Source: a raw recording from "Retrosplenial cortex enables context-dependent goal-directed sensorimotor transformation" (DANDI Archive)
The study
The authors ask how context changes cortical activity between sensation and movement. Thirsty head-fixed mice learn to lick for water within 1 s of a 3 ms whisker deflection, rewarded in only one of two background noises, which alternate every 20 trials.

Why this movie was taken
It is one of many imaging sessions collected during the task, not chosen for its content. Awake mouse PB176, left dorsal cortex through cleared skull, widefield; single cells are not resolved. jRGECO1a (line inferred) brightens with neuronal population calcium; blood volume and movement also alter brightness. One dF/F panel, black -2.1%, white +12.1%, relative to each pixel's 25th percentile; no haemodynamic correction. Anterior right, lateral up, midline along the bottom; top right corner is outside the brain. 200 frames, 0 to 29.85 s, each averaging 15 raw frames (0.15 s). Events: 2.9 s whisker deflection, pink noise (unrewarded), first lick ~3.4 s, no water; 11.1 s no-stimulus trial, brown noise (rewarded), no lick response; 21.1 s whisker deflection, noise not restated, no lick response. Other movements unlisted. Approximate positions (x from left, y from top, %): whisker S1 (36,42), whisker S2 (34,26), tongue/jaw M1 (74,52), whisker M1/M2 (70,81), retrosplenial (43,90).

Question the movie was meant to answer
Does cortical fluorescence change around the whisker deflections, the lick and the no-stimulus trial, and if so where and when?

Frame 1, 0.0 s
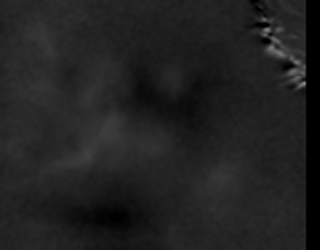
The left dorsal cortex of this awake, thirsty mouse is in a low-activity state, with small regional differences, about 3 s before the first whisker deflection. Each point pools calcium in many neurons and their processes: spikes and synaptic input let calcium in, jRGECO1a binds it and brightens, then fades over a few hundred milliseconds.

In other work, a deflection of a contralateral whisker reaches whisker S1 through brainstem and thalamus, then S2 and whisker motor cortex within tens of milliseconds; licking engages tongue/jaw M1 and often much of the dorsal cortex. The task asks whether context, the background noise, changes that route from sensation to movement. With 0.15 s per frame, the order of the earliest relays will probably be blurred.

Most of the cortex now sits near its own 25th-percentile level. Signal is slightly raised medial to whisker S1 and faintly near whisker M1/M2, and lowest in posterior medial cortex beside the retrosplenial area and in a band anterior to whisker S1. No stimulus has been given, so this patchwork is probably ongoing spontaneous activity, though blood volume could contribute to the dips. The sharp texture at the anterolateral brain edge suggests slight movement rather than neuronal signal.

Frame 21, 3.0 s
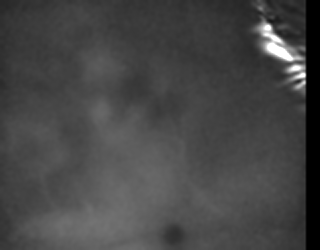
About 0.1 s after the whisker deflection and 0.4 s before the first lick, much of the dorsal cortex has brightened by about 2%, most strongly in posterior medial cortex around the retrosplenial area and medial to whisker S1. Two small foci near whisker S1 and S2 sit on this rise. Brief touch is known to evoke just such a pair in mice trained on a whisker task (PMC8285666), so they probably include relayed touch, although one trial cannot prove it: S2 was already slightly raised, and whisker S1 reached nearly 2% at 2.3-2.6 s without a stimulus. Tongue/jaw M1 rises only modestly, with no distinct focus.

Spontaneous activity was already shifting between regions. At 0.5-0.6 s a patch at probable tongue/jaw S1 reached 2-3%. At 1.5 s a large population medial to whisker S1, probably limb and trunk somatosensory cortex, brightened to about 4% and had mostly faded by 2.0 s. The anterolateral brain edge brightened both then and now, suggesting that the mouse moved each time. The present broad rise could therefore combine touch, arousal and movement preceding the lick, and brain motion may add to the signal.

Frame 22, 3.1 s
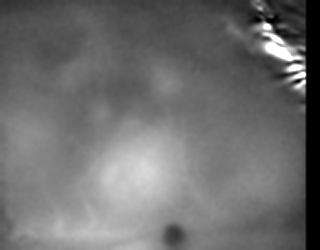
A broad wave of activity now engages most of the dorsal cortex about 0.25 s after the whisker deflection and just before the first detected lick. It peaks medial to whisker S1, in probable limb and trunk somatosensory cortex, where jRGECO1a rises within one frame from roughly 3-4% to 9-10%, with two adjoining maxima. The same territory was active spontaneously at 1.5 s, so the signal probably reflects posture or limb movement as the mouse prepares to lick, more than touch itself.

The foci at whisker S1 and S2 barely stand out as their surroundings catch up, so any sensory relay is being overtaken. A small focus between whisker S1 and tongue/jaw S1, which also accompanied the 1.5 s limb activity, may be orofacial cortex sensing early face movement. Tongue/jaw M1 and the medial frontal cortex rise more modestly, to 4-5%, without a sharp focus at tongue/jaw M1.

Midline veins brighten to about 8%, nearly as much as limb cortex. Vessels hold no indicator, so blood or brain motion already contributes near the midline, while the limb-shaped peak is more likely calcium.

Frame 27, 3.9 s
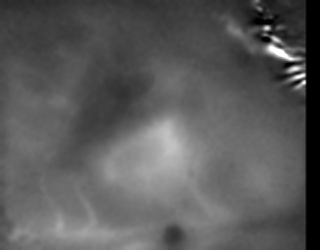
The cortical wave peaks just before the first lick, then subsides unevenly. Probable hindlimb and trunk cortex reaches about 12% near 3.3 s, fades by 3.6 s, and activity then strengthens at its anterolateral end, probably forelimb S1, which is the brightest territory at 3.9 s. This sequence suggests posture changes followed by forepaw movement or contact, though body movements were not listed.

Frontal cortex, including tongue/jaw M1, brightens broadly around the lick, reaching 5-6% at 3.3-3.5 s, and then declines. It has no sharp focus at tongue/jaw M1, so a lick-specific motor command cannot be separated from general movement or arousal. Orofacial and tongue/jaw S1 hold near 5% until 3.8 s, while hindlimb cortex fades, which sensory input from the mouth could explain.

Whisker S1 falls below its neighbours, forming a low-signal band bordering the active limb cortex. Its neurons have probably quietened or been inhibited, but a delayed rise in blood volume, absorbing light, could deepen the dip. Vessels near the midline have stood out since 3.1 s, so blood or motion does contribute. No water came, so none of this reflects reward.

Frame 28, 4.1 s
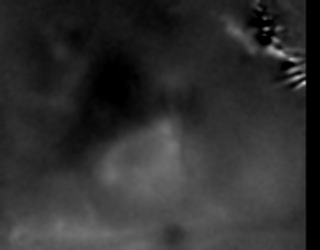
The cortical wave linked to the lick now collapses across nearly the whole hemisphere, about 0.6 s after the first lick and 1.2 s after the deflection. Probable forelimb S1 falls from about 8-9% to 4%, and lateral cortex, from probable visual cortex to tongue/jaw S1, loses 3-4%. Medial cortex, from retrosplenial to whisker M1/M2, declines least, by about 2%. Limb cortex stays above its surroundings, with small maxima at its anterolateral and posterior ends, so limb input probably has not fully stopped.

Cortex at and between whisker S1 and S2 sinks to about -2%, the bottom of the display range. Reduced firing or inhibition after the movement could contribute. Roughly halving within 0.15 s is fast, but in other work jRGECO1a halves in 110-180 ms in one family of transgenic mice (PMC6181368) and 390 ms after viral expression (PMC4846379), so calcium release alone may or may not suffice. Midline vessels also lose contrast, so blood absorbing light, or the brain shifting as the mouse settles, probably shares in the fall.

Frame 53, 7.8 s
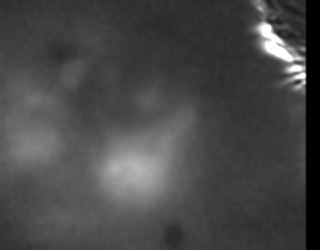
The mouse's cortex settles into a local pattern: probable hindlimb and trunk cortex becomes active again, with no listed stimulus or lick, while frontal cortex falls quiet. Its jRGECO1a signal climbs from about 4% to 7-8% by 4.5 s, peaks near 9% at 5.1 s and stays at 6-9% to 6.9 s. That outlasts the indicator's decay, so its neurons must keep firing, probably driven by sustained posture or limb movement. A lapse to about 3% at 7.2 s and recovery by 7.8 s suggest a second bout. The forelimb end joins strongly at 4.4 s, then takes less part. Tongue/jaw M1 stays between about -1% and 1%, so limb-cortex activity is separable from licking.

Posterior cortex, probably visual, rises to nearly 3% at 5.8 s and 5% at 7.8 s, perhaps through arousal or movement. A small focus posterior to whisker S2 persists through much of the interval; auditory cortex is one possibility.

Whisker S1 recovers from about -2% to 1-2%, so its dip was transient. At 4.2-4.5 s branching vessels darken across limb and lateral cortex, as expected if blood flowed in after the wave, so extra blood probably deepened that dip.

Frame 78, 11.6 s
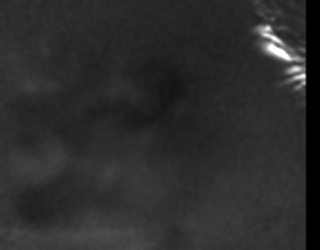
The cortex falls back to a quiet state before the no-stimulus trial and is still quiet 0.5 s into it. Probable limb and trunk cortex first fires through two more bouts. One reaches 9-10% at 8.1-8.3 s, spreading toward the forelimb end, and fades to about 3% by 8.9 s. The other jumps to about 9% at 9.2 s, when medial cortex and the midline veins brighten abruptly too, so blood or motion shares in that rise. By 10.4 s the signal has dropped to 1-2%, as expected if limb movement stopped and the indicator released its calcium.

A small focus beside whisker S1 at 10.9 s, possibly whisking, and a rise in probable visual cortex to nearly 3% at 11.1 s both begin before the trial, so they are spontaneous. At 11.6 s most areas sit near 0-1%, with no focus at whisker S1, S2 or tongue/jaw M1, matching the missing touch and lick. The background noise changed at an unlisted time since the first trial, so any response to that change cannot be identified.

Cortex anterior to whisker S1 dips repeatedly, at 9.0, 10.4 and 11.1-11.6 s, from quieter firing or extra blood; one wavelength cannot separate these.

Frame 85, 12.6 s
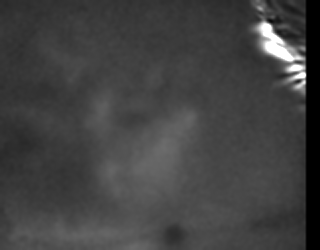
Limb cortex fires in a brief bout during the no-stimulus trial, then joins a hemisphere-wide rise after the 1 s response window. From a small posterior focus at 11.7 s, activity fills probable hindlimb and trunk cortex and reaches its forelimb end, near 3-4% by 12.0 s. At 12.3 s an arc anterior to whisker S1, the area that kept dipping, brightens too; this may be orofacial input. By 12.4 s most signal has faded, at a pace jRGECO1a release can explain. Similar bouts occurred outside trials, so small body movements are likelier than a delayed response to trial onset.

At 12.6 s nearly all cortex gains 1-2% in one frame. Arousal or movement could recruit it, but the brain edge and a midline vessel also change, so motion or blood may contribute. Limb cortex re-brightens, and a focus appears beside whisker S1 without a deflection, possibly from whisking. Tongue/jaw M1 rises only with its surroundings, consistent with no lick.

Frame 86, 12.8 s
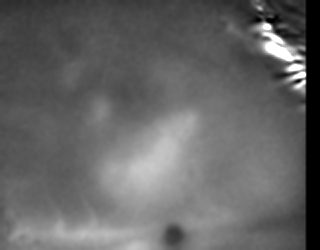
Limb cortex now leads a strong, hemisphere-wide activation about 1.7 s after the no-stimulus trial began, past the response window. In one frame, jRGECO1a in probable hindlimb and trunk cortex climbs from about 3-4% to 8-9%. The active strip reaches the forelimb end, as expected if many neurons fire together during a posture or limb movement.

Medial frontal cortex and tongue/jaw M1 rise with it, to roughly 4-5%, without a tongue/jaw focus. This closely resembles the 3.1 s wave, yet there was no deflection and no lick response, so that earlier pattern probably reflected mainly general movement and arousal. A late, unlisted lick remains possible.

Whisker S1 lags again, with low signal just anterior to it, while the small focus beside it persists, perhaps from whisking. Posterior midline vessels with side branches now stand out, so motion or blood adds to the rise, but the limb-shaped peak argues for a large calcium component.

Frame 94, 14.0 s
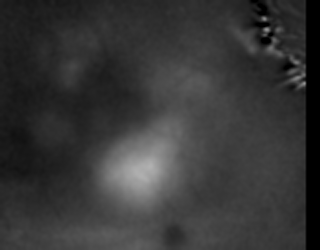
The mouse's limb cortex keeps firing as the hemisphere-wide wave dies away, and activity narrows to local populations. Probable hindlimb and trunk cortex peaks near 11-12% at 12.9 s and is still about 9% at 13.8 s. Its forelimb end and frontal cortex, including tongue/jaw M1, are fading by then. Such a plateau probably needs continued firing from sustained posture or hindlimb movement. By 14.0 s it is near 7-8% and most other cortex is at 0-2%.

A focus anterior to whisker S1 emerges from about 13.0 s and stays near 5-6% to 13.8 s, standing out ever more sharply as tongue/jaw M1 falls from about 5% to 3%; it then dims and spreads toward tongue/jaw S1. This independent timing supports local neuronal activity, probably orofacial input from face or mouth movement, though tongue/jaw M1 forms no focus.

Whisker S1's neighbouring focus disappears, leaving a dip toward S2 like the one after the first lick, so that dip needs no deflection. Frontal cortex and midline vessels dim at 13.2 s and re-brighten together at 13.3 s, suggesting a shared blood or motion component.

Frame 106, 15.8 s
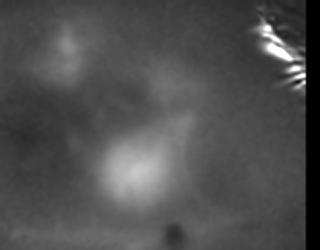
The mouse's limb cortex keeps firing with no stimulus or listed lick, first largely alone and then as part of a hemisphere-wide rise. Probable hindlimb and trunk cortex fluctuates at about 5-7% through 15.5 s, with its forelimb end joining in, while frontal cortex, including tongue/jaw M1, sits near 0%. This outlasts jRGECO1a decay, so posture or limb movement probably keeps driving these neurons. The focus anterior to whisker S1 persists weakly, probably from orofacial input, and a small posterior focus, possibly visual, appears at 15.2-15.5 s.

By 15.8 s most cortex has gained about 2% and limb cortex reaches 8-9%, perhaps through arousal. The brain edge brightened by 14.3 s, as if the brain had shifted, but barely changes during this later rise, making motion a less likely cause; blood remains possible. Posterior to whisker S2, the recurring focus strengthens to about 5% and extends laterally, so a local population, possibly auditory, is more active. Whisker S1 rises only with its surroundings.

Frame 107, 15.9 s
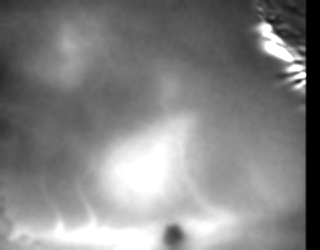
The mouse's hemisphere-wide rise surges in one frame, again led by limb cortex and again with no stimulus or listed lick. Probable hindlimb and trunk cortex climbs from 8-9% to beyond the 12% display limit, and its forelimb end joins strongly, as expected if a vigorous limb or posture movement drives these neurons. Frontal cortex, including tongue/jaw M1, rises from about 2% to 6% without a tongue/jaw focus, while whisker S1 lags near 4%. The recurring focus posterior to whisker S2 gains little, so its population probably has a different drive.

The midline sinus and its branching veins brighten most abruptly, to saturation in places. Vessels hold no indicator, so less absorbing blood or brain displacement must contribute; straining during movement could do either. The midline landmark stays in place, arguing against a large sideways shift, but depth movement remains possible. The retrosplenial rise beside these vessels therefore cannot be read as firing, whereas the limb-shaped peak probably still contains calcium.

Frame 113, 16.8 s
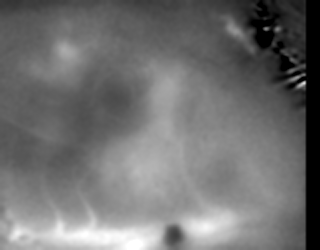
The burst in the mouse's limb cortex ends while activity moves toward probable orofacial cortex. Probable hindlimb and trunk cortex stays at or beyond 12% through 16.2 s, then fades to about 8% by 16.8 s. jRGECO1a release can explain that pace, so firing has probably slackened as the limb or posture movement ends. Meanwhile the focus anterior to whisker S1 strengthens, peaking near 8% at 16.6 s, then joins the forelimb end as a continuous strip. This opposite timing argues for local firing, perhaps from face or forepaw movement such as grooming.

Frontal cortex, including tongue/jaw M1, stays near 5-6% without a tongue/jaw focus. Whisker S1 sinks to about 2-3%, again bordering active cortex. The population posterior to whisker S2 dims, then sharpens laterally, following its own course.

The brain edge darkens in steps at 16.2 and 16.8 s, so the brain has probably shifted again. Midline veins stay bright as limb signal fades, so the blood or motion component partly outlasts the neuronal burst.

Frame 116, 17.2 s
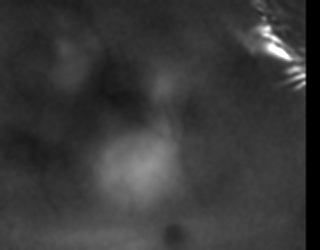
The mouse's hemisphere-wide activation collapses, leaving probable hindlimb and trunk cortex as the main active population. That area falls from about 8% to 6% in one frame and then nearly holds while its surroundings keep dropping, so its neurons probably still fire, or fire anew, with sustained posture or limb movement.

Frontal cortex, including tongue/jaw M1, drops from about 5-6% to 1%. The focus anterior to whisker S1 shrinks to about 3%, as expected if face or forepaw movement ends, and the population posterior to whisker S2 also fades. Whisker S1 and cortex between it and limb cortex sink to about 0%.

Midline veins lose most of their brightness in the same 0.45 s, so returning blood or brain settling probably shares in the fall with jRGECO1a release. The brain edge flickers back and forth while the decline stays steady, so sideways motion alone explains it poorly.

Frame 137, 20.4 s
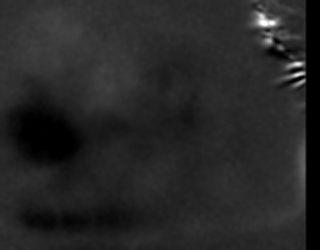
The mouse's limb cortex fires through another long bout and then falls silent, so the cortex is quiet 0.7 s before the second whisker deflection. Probable hindlimb and trunk cortex climbs to about 10% at 18.3 s, with its forelimb end active. It narrows to a hindlimb-centred focus near 8% at 19.4 s, then fades to about 0% by 20.4 s. That probably means posture or limb movement stopped. The brain edge flares at 18.2 and 19.5 s, which supports movement during the bout. Tongue/jaw M1 stays low, with no listed lick.

Posterior lateral cortex, probably visual, is active too, near 6% at 17.7, 18.5 and again 19.7 s, when limb cortex is already fading. By 20.4 s much of it has dropped below -2%, along with a weaker band near retrosplenial cortex. These areas often fluctuate together in other work, so a shared pause in firing or synaptic input is plausible. A delayed blood increase could deepen the dip, but more strongly active limb cortex shows none, so activity-driven blood alone explains it poorly.

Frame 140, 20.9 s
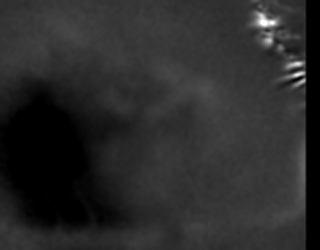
Posterior cortex falls into a deep, spreading low-activity state 0.2 s before the second whisker deflection, so the touch cannot have caused it. The two earlier dips first shrink by 20.6 s, and a new one forms near retrosplenial cortex at 20.7 s. Within the next frame, signal below -2% spreads from probable visual cortex to the medial posterior and retrosplenial areas. Such a fast, joint drop suggests a synchronized pause in firing and synaptic input, as described in quiet wakefulness (PMC5444901), with jRGECO1a losing calcium.

Fine veins stay paler than the tissue they cross. Because vessels hold no indicator, this favours calcium loss in the tissue over swelling of those veins, though capillary blood could still add to the dip.

Probable tongue/jaw S1 brightens to about 2% from 20.6 s, perhaps with slight face movement. Frontal cortex, including tongue/jaw M1, stays near 1%, and whisker S1 near 0%, without a focus. The cortex is therefore quiet at the front and depressed at the back just before the touch.

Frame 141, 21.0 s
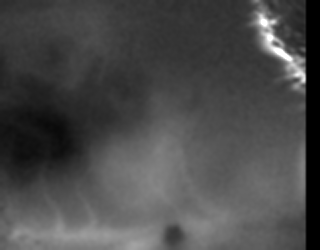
The mouse's medial cortex rebounds from its quiet state, with probable hindlimb and trunk cortex climbing from about 1% to 4-5% in one frame. Medial posterior cortex rises from below -2% to about 3%, and retrosplenial cortex to nearly 5%, whereas probable visual cortex stays near -1 to -2%. The synchronized pause is probably ending unevenly as neurons resume firing, perhaps with arousal or a posture movement.

Whisker deflection is listed at 21.1 s, so this 0.15 s average falls before it or overlaps only its first moments. Whisker S1 and S2 stay near 1% without a focus, so touch is an unlikely cause. Medial frontal cortex, including whisker M1/M2, gains about 3%, and tongue/jaw M1 about 1%, with no focus.

The brain edge brightens sharply, and midline veins rise by about 6%, while the midline landmark stays in place. Body movement with slight brain displacement, or less absorbing blood, therefore probably adds to the rise, particularly beside the veins, but the limb-shaped peak still suggests calcium.

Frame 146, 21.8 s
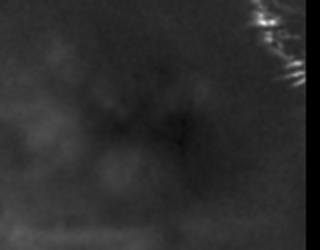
The mouse's cortex shows no distinct touch response at whisker S1 or S2 after the second deflection; both fall slightly relative to their surroundings. Instead, the movement-like activation that began just before it completes its course. At 21.1 s probable hindlimb and trunk cortex reaches about 8%, with its forelimb end joining briefly, and whisker M1/M2 about 5%. Limb activity then narrows and fades to about 1% by 21.8 s. jRGECO1a release can explain that fall if firing soon stops.

Posterior to whisker S2, a small population brightens at 21.1 s, and another anterior to whisker S1 follows at 21.3-21.5 s; both soon fade. Sound or touch could drive the first, and face movement the second, but both sites were also active without stimuli.

Tongue/jaw M1 falls toward 0% without a focus, consistent with no lick. Probable visual cortex recovers to about 2% by 21.3 s, while limb cortex is still active. Whisker S1's medial border and forelimb cortex dip near -1%, from quieter firing or added blood. Midline veins brighten to about 9% and dim with the burst, so blood or motion contributes, and the whisker M1/M2 rise beside them cannot be read as touch-evoked firing.

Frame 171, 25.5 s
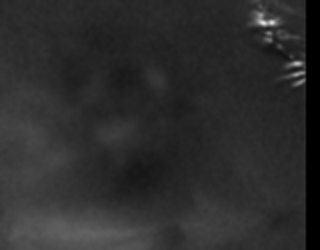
The mouse's cortex shifts from limb-led activity to brief, local activity in whisker, tongue/jaw and posterior cortex, with no listed stimulus. At whisker S1, a focus near 2-3% appears at 22.5 s, and a stronger one, near 4%, at 24.9 s, with its centre slightly anterior to the marked site and spreading toward S2. It has largely faded by 25.5 s. Coming 3.8 s after the deflection, this may reflect whisking or self-touch. Probable tongue/jaw S1 brightens at 22.9 and 23.9 s and peaks near 3.5% at 24.6 s, as facial movement would predict. Because a whisker S1 population can stand out here, the missing focus after 21.1 s argues against a large, lasting touch response, though averaging may hide a brief one.

Probable hindlimb and trunk cortex rises briefly to 2% at 22.7 s, then sinks to about -1% from 23.3 s, from quieter firing or added blood. A small dip to about -1.5% opens at the border of visual and limb cortex at 22.9 s and passes to medial cortex beside the retrosplenial area at 23.1 s, so this pause is local and moves. Probable visual cortex then reaches 4% by 23.7 s. Tongue/jaw M1 forms no focus.

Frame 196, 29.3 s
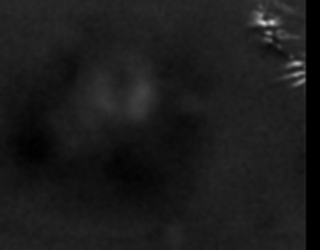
The mouse's cortex moves into local pauses and rebounds. Probable limb cortex first rises briefly to about 3% at 25.8 s, as the brain edge flickers with a probable small movement; it then sinks to -1 to -2%, probably because the animal is still. Probable visual cortex brightens to about 3% at 26.0 s, falls below -2% by 26.9 s, recovers, then sinks again by 29.3 s.

The deepest pause starts as a small dip at probable tongue/jaw S1 at 27.3 s. It expands at 27.6 s, partly recovers, and by 28.1 s covers lateral frontal cortex, including tongue/jaw M1, below -2%. By 28.7 s the same territory rebounds, peaking near 3.5-4% about where the dip began, while limb cortex is still low. Probably its neurons fell silent together and resumed together, as in quiet wakefulness in other work. The steady brain edge argues against motion, and blood rarely reverses this fast.

Populations near whisker S1 brighten at 26.7-27.3 s, one anterior to it flashes above 3% at 27.9 s beside the pause, and two foci near 1-1.5% flank whisker S1 at 29.3 s. Without a listed stimulus, whisking or spontaneous activity could explain them.

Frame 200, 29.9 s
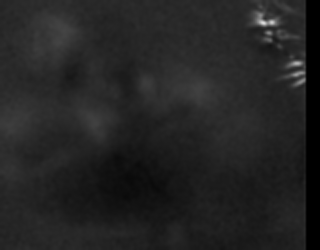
The mouse's cortex ends the recording in spontaneous, local activity that moves between populations while limb cortex stays low, near -1%. The foci flanking whisker S1 fade, leaving one anterior to it at 29.6 s. By 29.7 s, cortex between whisker S1 and S2 has fallen to about -2%, then regains 1-2% in one frame. Weak foci now lie posteromedial and anterior to whisker S1, the latter reaching probable tongue/jaw S1. With the brain edge steady, a brief pause in firing fits this fast reversal better than blood or motion.

Posterior lateral cortex, possibly auditory or higher visual, brightens in two patches at 29.6 s and spreads, without a listed event. Probable visual cortex meanwhile recovers.

Across the movie, the clearest event-related change is the broad wave around the lick, but similar waves arose without stimulus or listed lick. The first deflection leaves weak foci at whisker S1 and S2 that fit touch, the second leaves none, and the no-stimulus trial evokes nothing distinct. One session cannot reveal a context effect.

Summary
The mouse's dorsal cortex moves between quiet states, local bouts and hemisphere-wide waves, which jRGECO1a reports as pooled calcium, with blood and motion adding to the signal. Sensory input, movement and arousal can all drive such activity. The cortex starts fairly quiet, with brief spontaneous activity in probable tongue/jaw and limb cortex. After the first deflection, a broad wave peaks near 3.3 s around the lick and collapses by 4.1 s. Probable hindlimb and trunk cortex then fires in long, local bouts (4.5-9.6 s), which outlast the indicator's decay and so probably reflect sustained posture or limb movement. Similar waves, also led by limb cortex, arise at 12.6-12.9 s and 15.8-16.2 s without a deflection or listed lick. Posterior cortex falls below -2% by 20.9 s, and limb cortex surges at 21.0 s, around the second deflection. From about 23.3 s limb cortex stays low apart from a brief rise at 25.8 s, while foci and pauses move through other areas, including a lateral frontal pause and rebound at 28.1-28.7 s. Spontaneous, probably movement-related activity therefore dominates this session.

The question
The movie answers partly. Fluorescence clearly changes around the first deflection and lick: a broad rise at 3.0-3.1 s, led by limb cortex, peaks near 3.3 s and collapses by 4.1 s. Touch, movement and arousal overlap here, and tongue/jaw M1 forms no sharp focus. Weak foci at whisker S1 and S2 at 3.0 s match the pair known to follow a whisker deflection (PMC8285666) and seen in other recordings of this task, so they probably include touch; a similar whisker S1 rise at 2.3-2.6 s came unprompted, so one trial is not proof. At 21.0-21.8 s a wave begins before or at the second deflection, without a whisker focus. The no-stimulus trial starts quietly (11.6 s); the limb bout at 11.7-12.4 s and later wave resemble unprompted ones. Averaging may hide brief responses. The background noise changed at an unlisted time, so context cannot be judged.

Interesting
1. Cortical territories pause and rebound separately: posterior cortex at 20.4-21.0 s, lateral frontal cortex, starting at probable tongue/jaw S1, at 27.3-28.7 s. This could be local synchronized silence in quiet wakefulness. I am fairly sure it is largely neuronal: fine veins stay paler than the tissue at 20.9 s, the brain edge is steady during the frontal pause, and a tdTomato mouse imaged in the same task shows no comparable local dips away from the brain edge. Electrode recordings with pupil tracking and haemodynamic correction would test it.

2. Probable limb cortex stays active for seconds while frontal cortex is quiet (7.8 and 15.5 s), and leads the large waves. It may report posture or limb movement. I am fairly sure firing is sustained, since the tdTomato mouse shows no limb-shaped peak, but less sure of its cause. Midline veins brighten in tdTomato too, so the rise beside them is not trustworthy. Body video and paw tracking, aligned to each bout, would test it.

3. Whisker S1 or its border often lags or dips beside active limb cortex (3.9-4.1, 12.8 and 16.8 s), without needing a deflection. This could be inhibition between body maps or blood absorbing light; vessels darken nearby at 4.2-4.5 s, which favours some blood. Confidence is low. Two-wavelength imaging and interneuron recordings would separate them.

